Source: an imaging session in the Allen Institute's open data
# A one-second pause reveals a sequence of cells in the visual cortex of a running mouse

A mouse runs at about 40 cm/s while the same striped pattern flashes before it every 0.7 seconds. Now and then the screen stays grey for a full second. Its visual cortex does not fall quiet. More than a quarter of the recorded neurons become active, some early and some late, until the population as a whole is as active during the blank as it is at the peak of its response to the stripes.

This looks like a signal that something expected has failed to arrive, and part of the evidence fits that reading. The activity is about twice as large when the rhythm is steady as when it is irregular, and its later part comes a third of a second sooner. But it begins before anything is overdue, and the irregular stream was also slower. A rebound whose size and pace are set by recent stimulation would explain it equally well. Meanwhile the animal's speed keeps changing how strongly cells answer the stripes.

## The circuit and the experiment

The primary visual cortex (V1) receives the eye's signals through the thalamus, chiefly in layer 4, and passes them to layers 2/3 and 5. The neighbouring lateromedial area (LM) is one of its main targets and sends feedback to it. In both areas inhibitory neurons help decide which cells respond, and running and arousal change that balance.

In this Allen Institute OpenScope session, a four-month-old male mouse carried a calcium indicator, jGCaMP8s, targeted to the cell bodies of excitatory and inhibitory neurons alike. One patch of each area was imaged at four depths, about 9.5 times a second for 73 minutes. The account rests on 887 cells in V1 and 876 in LM. The depths, near 50, 160, 310 and 410 µm, correspond roughly to the top of the cortex, layer 2/3, layer 4 and upper layer 5. Activity is given as percentage change in fluorescence (ΔF/F).

The mouse had no task. Among other stimuli, it saw full-screen drifting stripes, called gratings, for 0.37 s at a time, in three settings:

- **Steady.** One grating repeated for 27 minutes, almost always after 0.33 s of grey. A few came early or slightly late, and 68 intervals (3%) were long pauses of about a second.
- **Mixed.** Gratings of 14 directions came in the same rhythm, with occasional long pauses, for six minutes before and six minutes after the steady block.
- **Irregular.** Later, the repeated grating returned for six minutes at unpredictable intervals averaging 0.83 s, a third of them a second or longer.

Direction-specific responses appeared about 0.1 s after each grating began. The mouse covered about 1.2 km and ran for 94% of the steady block, so what follows mostly describes an aroused, moving animal. All measurements come from this one session; other work and guesses are marked as such.

## What happens in a pause

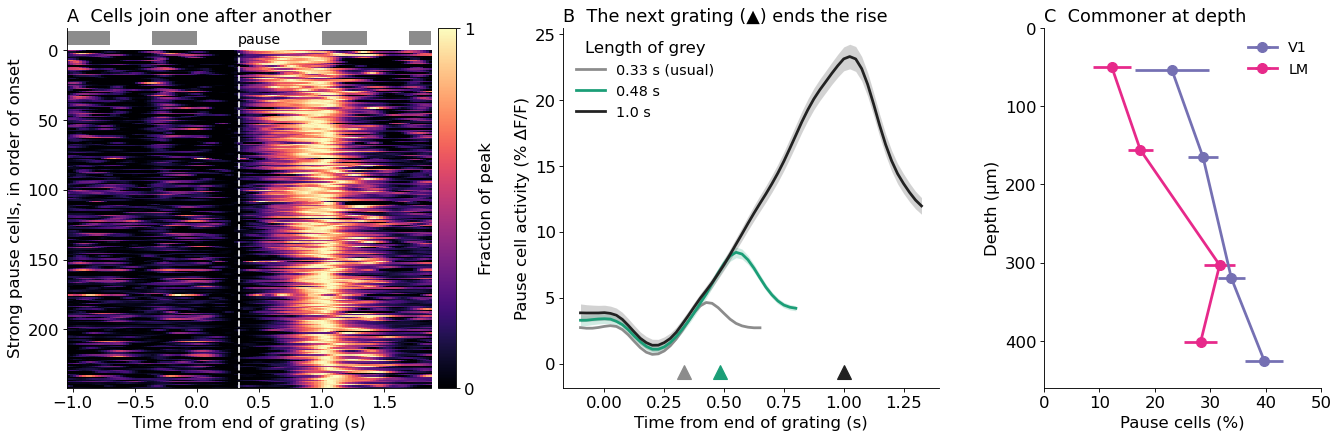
*A: strongly responding pause cells, ordered on one set of pauses and shown on another. Grey bars are gratings, and the dashed line marks when the next was due. B: their wider group during three lengths of grey. C: their share of cells at each depth. Bands and error bars in all figures are standard errors.*

### 1. More than a quarter of cells climb when the screen stays grey

During long pauses in the steady block, 505 cells (29%) rose above both their level at the end of a normal interval and their level had the grating come. Call them pause cells. Another 19% fell. The typical pause cell gained 9% ΔF/F, and 24 gained more than 50%. The same cells responded in two separate sets of pauses (r = 0.96), whereas randomly chosen normal cycles yielded no such cells. The rise was about seven times larger in the cell bodies than in the tissue around them.

Pause cells were commoner at depth. In V1 they made up 29% of cells in layer 2/3, 34% near layer 4 and 40% in the deepest plane. In LM the shares were 17%, 32% and 28%. The deepest V1 responses were mostly weak, however, and cells gaining more than 10% ΔF/F were commonest near layer 4.

The climb began about 0.2 s after each grating ended, before the next was due. It followed the same path whether the grey lasted 0.33, 0.48 or 1.0 s, and turned down within about 0.1 s of the next grating's arrival. The circuit thus starts this response on every cycle, and a pause lets it run.

The probable mechanism is release from suppression left by the grating. Electrical recordings in other mice likewise show visual cortical firing ramping straight through an omitted image, with no step at the expected time (Science Advances, 2025; PMC12094227).

### 2. Pause cells start in a repeatable order, often led by cells that gratings suppress

The 242 strongest pause cells did not rise together. Most reached a quarter of their final level between 0.38 and 0.73 s into the grey. Each tended to keep its place in the order from one set of pauses to another (rank correlation 0.69), and even in the irregular block (0.64). Which cells are active therefore carries information about how long the screen has been blank.

The session ended with minutes of nearly blank screen, showing only small patches of stripes, which gives a rough baseline. Against it, the mixed gratings suppressed 18% of all cells, including 47% of the 81 earliest pause cells but only 21% of the 77 latest. Of those late cells, 57% were driven by some direction. Both groups overshot the baseline, reaching about 29% ΔF/F in a pause against 7–9% on the nearly blank screen. Two thirds of the early cells lay in V1, while most late ones lay in LM.

The sequence seems to have two sources. Cells held down by gratings in general escape first. Ordinary visually driven cells join later, perhaps as inhibition wanes and recurrent excitation spreads. Inhibitory neurons containing vasoactive intestinal peptide (VIP) are known to be suppressed by high-contrast gratings (eLife, 2020; PMC7591255), and may be among the early cells. They are too rare to account for 29% of cells, however, and this recording cannot identify cell types.

## The recent past sets the size and pace

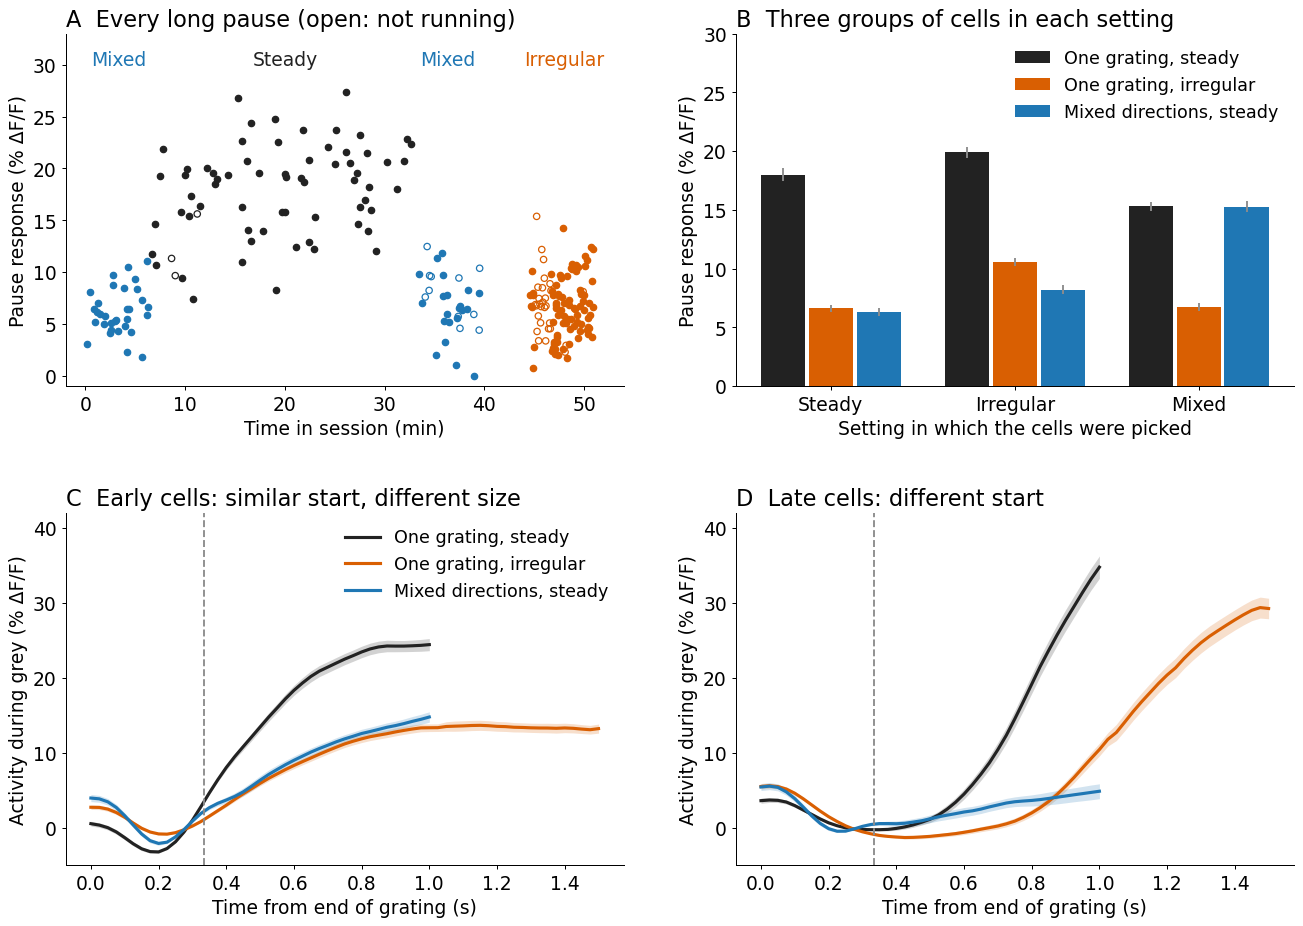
*A: the rise in pause cells during the last quarter of a one-second blank. B: the same rise in cells picked in each setting, on pauses not used to pick them. C, D: early and late cells during grey. The dashed line marks the usual end of the interval. In B–D the mouse is running.*

### 3. The response is about twice as large in the fast, steady rhythm

The same second of grey raised cells picked in the steady block by 18.4% ΔF/F there, 6.6% in the irregular block and 6.2% in the mixed blocks. That choice of cells favours the steady block. Cells picked in the irregular block responded 1.8 times more in the steady one, and for cells picked in the mixed blocks that ratio was 2.3, so a doubling is the fairer figure.

The enlargement developed quickly. The first three pauses of the steady block gave 11–15%, and a pause 66 s in gave 19%. When mixed directions returned, the response fell back to 6.3%, against 6.1% beforehand, which argues against slow drift in the recording. Nor does arousal explain it. The mouse ran at 41 cm/s during steady-block pauses and 42 cm/s during irregular ones, and the difference was unchanged at equal pupil size.

For some cells the beat alone was enough. Those picked in the mixed blocks rose by 15% in both settings with a fast, steady beat, but by only 7% in the irregular block. Repeating one grating brought in twice as many cells as mixed directions did. No mixed-block pause followed that particular grating, so its direction may matter as well as its repetition.

There was little sign of a general alarm for broken timing. An early grating raised mean activity no more in the steady block, where it broke the rule, than in the irregular block (0.7 versus 1.1 percentage points). The mouse sped up by about 4 cm/s and its pupil widened by under 1%, both marginal effects that came only after a pause had ended.

One long pause weakened the next. The nine pauses within three seconds of the last gave 13.7%, against 19.5% after more than eight seconds, though half of this gap reflects a higher starting level. Closely spaced pauses in the irregular block gave just 6.1%, so spacing explains only part of the effect of context.

A plausible mechanism is an aftereffect that dense stimulation builds up and each pause partly discharges. It could lie in adapted inhibitory neurons or in their depressed synapses.

### 4. Late cells shift their timing with the recent intervals

Context acted differently on the two ends of the sequence. Early cells started at about the same moment in every setting and changed in size, levelling off near 25% ΔF/F in the steady block and reaching 13–15% in the others.

Late cells changed their start. They crossed 10% ΔF/F at 0.69 s in the steady block and at 1.02 s in the irregular block, a delay of 0.33 s (95% interval 0.27–0.38). Given a 1.5 s pause they reached 29%, not far from the 35% they reached in one second under the steady rhythm. After mixed directions they barely rose within the second available, so they also depend on what was shown. Late cells picked from the irregular block showed a similar delay, 0.27 s.

The timing also moved from pause to pause within the irregular block. Allowing for fluorescence left over from earlier pauses, late cells rose about 0.1 s sooner when the two preceding intervals had been shorter than usual than when they had been longer (48 pauses, rank correlation 0.4).

These cells are therefore not a fixed stopwatch. They come on sooner when the repeated grating has lately come faster, as a cell signalling "overdue" should. Yet a stronger rebound reaching a fixed threshold sooner would do the same. The session cannot separate the two, because gratings filled about half of the time in the steady block and only 31% in the irregular one.

Huang and colleagues (Science Advances, 2026; PMC13496207) found nearly identical responses to unexpected timing in regular and irregular streams, and attributed the ramps to intrinsic dynamics. Their standard interval was 1.5 s and lay in the middle of their irregular range. One guess that reconciles the results is that these cells track the recent pace of stimulation, whether or not it is regular.

## The body changes the answer to an unchanging grating

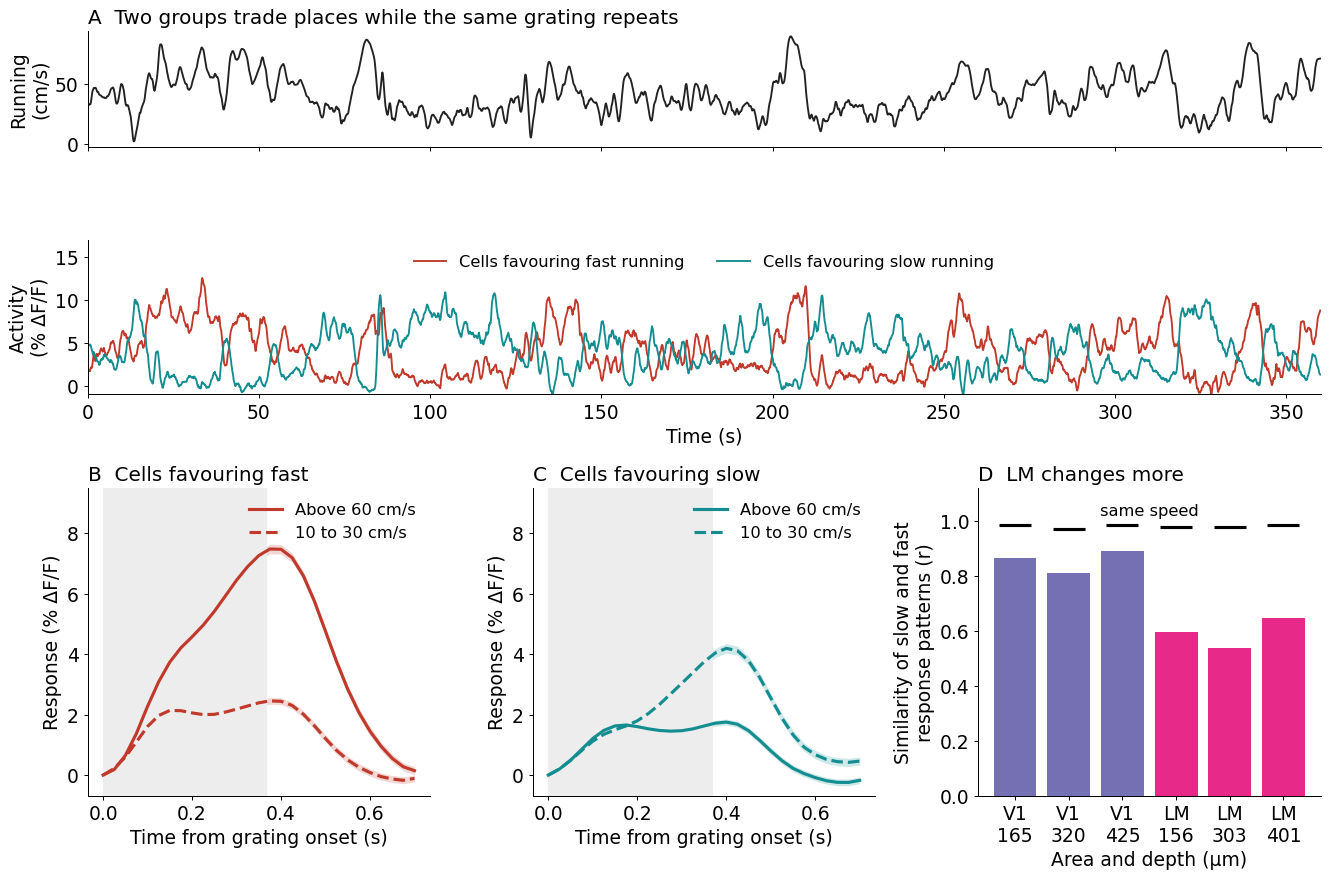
*A: six minutes of the steady block. B, C: responses to the grating (shaded) at two speeds, measured from the level at its onset, on trials not used to define the groups. D: how closely the pattern of responses across cells at slow speed matches that at fast speed.*

### 5. Speed shifts the balance among responding cells, more in LM than in V1

Because this mouse rarely stopped during the steady block, it reveals differences within running itself. As speed rose, 37% of cells became more active and 31% less active. Many effects were small, but 30% of all cells correlated with speed beyond ±0.2. Mean activity changed little between about 23 and 71 cm/s, from 3.4% to 3.9% ΔF/F, although more of it became locked to the grating.

Over that range, cells favouring fast running tripled their grating response, from 2.2% to 6.6%. Cells favouring slow running halved theirs, from 3.4% to 1.6%. The population gave away the animal's speed on a single cycle with a typical error of 4–5 cm/s, against 11 cm/s for always guessing the median.

LM was rearranged more than V1. The pattern of responses across cells was almost perfectly repeatable at one speed (r = 0.98). Between slow and fast running its similarity fell to 0.85 in V1 and 0.61 in LM, and LM changed more at each of the three well-populated depths. Still, 85% of V1's strong responders at slow speed, and 65% of LM's, remained so at fast speed.

Speed acted throughout the cycle. Even as a grating began, each group was about 4 percentage points more active at its favoured speed. In cells favouring fast running the response was nearly doubled by 0.15 s, whereas in those favouring slow running it diverged only later. A shift of the brain out of focus is an unlikely cause, since brightness between gratings changed by only a few percent and neighbouring cells had unrelated speed preferences. The pupil, 43% wider in running than at rest, widened only 8% more from slow to fast. With pupil and gaze accounted for, 65% of cells still followed speed, while about a quarter independently followed pupil size.

One guess is that a sustained speed signal biases competition within cortex. Other work shows that running recruits several classes of inhibitory neuron in a stimulus-dependent way (Neuron, 2018; PMC5946730), and that its effects differ in sign among visual areas (Nature Communications, 2022; PMC8967903). Which pathway carries speed here is unknown.

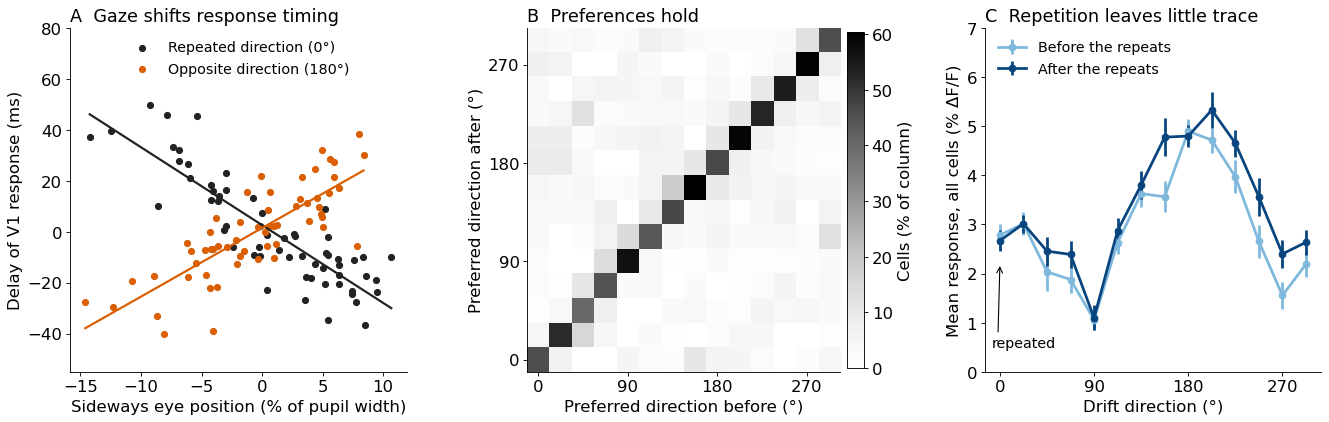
*A: each dot is one grating presentation. B, C: direction preferences and mean responses before and after the 27-minute steady block.*

### 6. Small shifts of gaze move V1's response by tens of milliseconds

The eye made about 5.4 rapid sideways jumps per minute during running and 1.2 at rest. Four in five went one way and accompanied a mean acceleration of 7 cm/s. The rest went the other way and accompanied a similar slowing.

Eye position mattered to 53% of cells beyond speed and pupil size, and most often near layer 4 of V1 (68%). It changed the timing of responses. A gaze shift of one tenth of the pupil's width brought V1's response to the repeated grating about 31 ms earlier. For the grating drifting the opposite way, the same shift made the response 27 ms later. Gaze tracked these delays closely from trial to trial (correlations of −0.86 and 0.81).

The reversal points to simple geometry, since a change in arousal would not flip with the direction of drift. Every grating started with its stripes in the same place, so moving the eye changed when a stripe reached each cell's receptive field. Layer 4 is known to be rich in cells sensitive to exact stripe position. Some of what looks like neural timing noise in a head-fixed mouse is an accurate report of a displaced image.

## What stays fixed

### 7. Repetition weakens responses while it lasts, but direction preferences survive

Responses depended on drift direction in 88% of cells, including 98–99% in the two deeper V1 planes. Among cells tuned before the steady block, 66% afterwards preferred the same direction or an adjacent one, where chance would give 21%. Another 12% switched to roughly the opposite direction along the same axis. Tuning curves were only slightly less alike across the half hour (r = 0.63) than within a block (about 0.71). The early responses were enough to identify 97% of the later gratings.

During running, the 129 cells preferring the repeated direction responded with 15.2% ΔF/F before its 2,239 presentations and 15.1% after. In between they gave only about 9%, a loss of two fifths that appeared within the first few repeats and was gone within about a minute of the last. Population responses to other directions rose by about a sixth, so a small lasting relative loss is possible. The population did favour the opposite direction over the repeated one, 4.9% versus 2.8%, but this bias was present before the block began. It could be inborn or left by earlier sessions.

Tuning probably rests on stable wiring, with fast, reversible adaptation laid over it. These cells were nearly as weakened in the irregular block, so their adaptation alone is unlikely to set the size of the pause response.

## What this session suggests

In this mouse, V1 and LM kept stable direction preferences while their activity also reflected how fast the animal ran, where it looked and how long the screen had been blank. The signal for blank time adjusted to recent stimulation within seconds to a minute. If it is a rebound, it could serve as a rough expectation without any dedicated comparison of predicted and actual timing. An irregular stream with the same average rate as the steady one would test this, because a rebound should stay large in it and a true timing prediction should weaken.

